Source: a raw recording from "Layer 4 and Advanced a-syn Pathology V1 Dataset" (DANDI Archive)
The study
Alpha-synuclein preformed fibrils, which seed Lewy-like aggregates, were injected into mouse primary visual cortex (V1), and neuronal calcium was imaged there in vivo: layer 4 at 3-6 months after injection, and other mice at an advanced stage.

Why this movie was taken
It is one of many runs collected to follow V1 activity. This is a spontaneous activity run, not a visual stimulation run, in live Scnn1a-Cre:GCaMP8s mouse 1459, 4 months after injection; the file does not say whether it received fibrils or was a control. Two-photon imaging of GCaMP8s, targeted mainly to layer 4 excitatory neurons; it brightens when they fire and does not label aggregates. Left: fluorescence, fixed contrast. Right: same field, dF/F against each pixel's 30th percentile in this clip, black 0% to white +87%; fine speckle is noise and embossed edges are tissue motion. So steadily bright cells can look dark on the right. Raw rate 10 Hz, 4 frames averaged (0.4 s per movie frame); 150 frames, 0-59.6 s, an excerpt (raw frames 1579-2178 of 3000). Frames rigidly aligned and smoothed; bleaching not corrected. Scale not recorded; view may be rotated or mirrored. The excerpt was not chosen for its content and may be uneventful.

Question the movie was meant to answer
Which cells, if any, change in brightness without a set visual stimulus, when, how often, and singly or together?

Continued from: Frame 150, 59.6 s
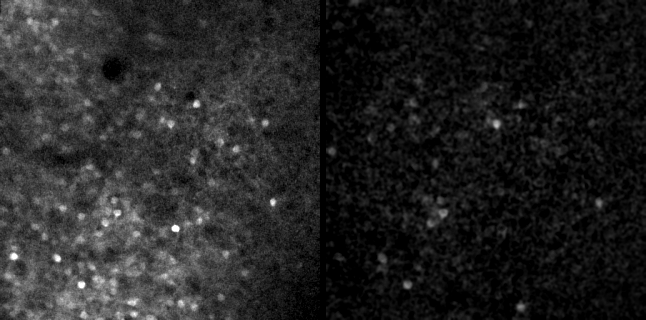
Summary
Layer 4 excitatory neurons normally relay thalamic visual input to local partners and upper layers. Without a set stimulus, thalamic drive, recurrent excitation and arousal can still make them fire, and GCaMP8s reports the resulting calcium. Here activity was sparse and passed between changing small sets of cells while most somata stayed near baseline.

Some cells flared for about a second, as at 4.8 s beyond the small vessel gap. Others stayed bright for seconds, probably through repeated spiking: a dense-region neuron from 25.2 to about 34 s, a sparse-region neuron from 34.0 to about 37 s, and another dense-region cell from 42.4 to 46.4 s. An outer-edge soma stayed raised from about 3 to 31 s. Several cells came back: the distant pair's brighter member near 2-6, 11-13, 21-24 and 30-33 s, the neuron between the large and small vessel gaps near 2-4, 8-9, 10-12 and 16-23 s, and the sparse-region neuron again at 50 s.

Broader rises with neuropil appeared around 25.2, 34.0, 50.0 and 56.8 s, each falling within about a second of its peak. Sideways tissue shifts clearly accompanied those at 34.0 and 50.0 s; the other two came with little detectable movement. After 34.0 s the neurons active until then dimmed together and a new set took over, but the brightest soma stayed reduced until about 41 s, so a lasting focus change may have exaggerated this.

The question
The movie answers this partly. It clearly shows that individual neurons change without a set stimulus, mostly singly or in small overlapping groups with staggered onsets. At 17.2 s the cell between the vessel gaps is active; at 33.6 s scattered cells are; at 48.8 s the outer-edge soma nearly stands alone; at 59.6 s a soma near the small vessel gap leads with a dense-region cluster. Some cells respond once, others two to four times, but one minute is too short for reliable rates, and 0.4 s averages hide spike timing. Togetherness remains unresolved: 25.2 s (local) and 56.8 s (field-wide) are the best candidates because the tissue pattern held steady, while 34.0 s is the broadest change in the neuropil but the most confounded by movement. No fibril effect can be judged.

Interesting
First, several neurons stay bright for 3-9 s and one for nearly 30 s, far longer than the brief flares. This probably means sustained spiking, but slow calcium clearance, strong buffering by the indicator or slow focus drift could prolong it. I am fairly sure of the durations, less of the cause. Cell-attached recording during imaging would separate these.

Second, neuropil lifts occur both with and without tissue shifts, and another run from the same mouse shows lifts of about 10-17% with no consistent loss of tissue match. That favours a neural component, with moderate confidence at 25.2 and 56.8 s and low confidence at 34.0 s. Arousal or body movement might both excite the network and shift the brain, although in other work running engages fewer excitatory V1 cells in darkness than during visual stimulation (PMC5030095). Pupil and running records, plus a calcium-independent reference label and axial motion tracking, would test it.

Third, some somata are persistently bright yet often show little dF/F. High expression, raised resting calcium or indicator filling the nucleus could explain this; I cannot choose. Higher-resolution stacks, lifetime imaging of a suitable calcium sensor, and later aggregate staining of the same cells could.

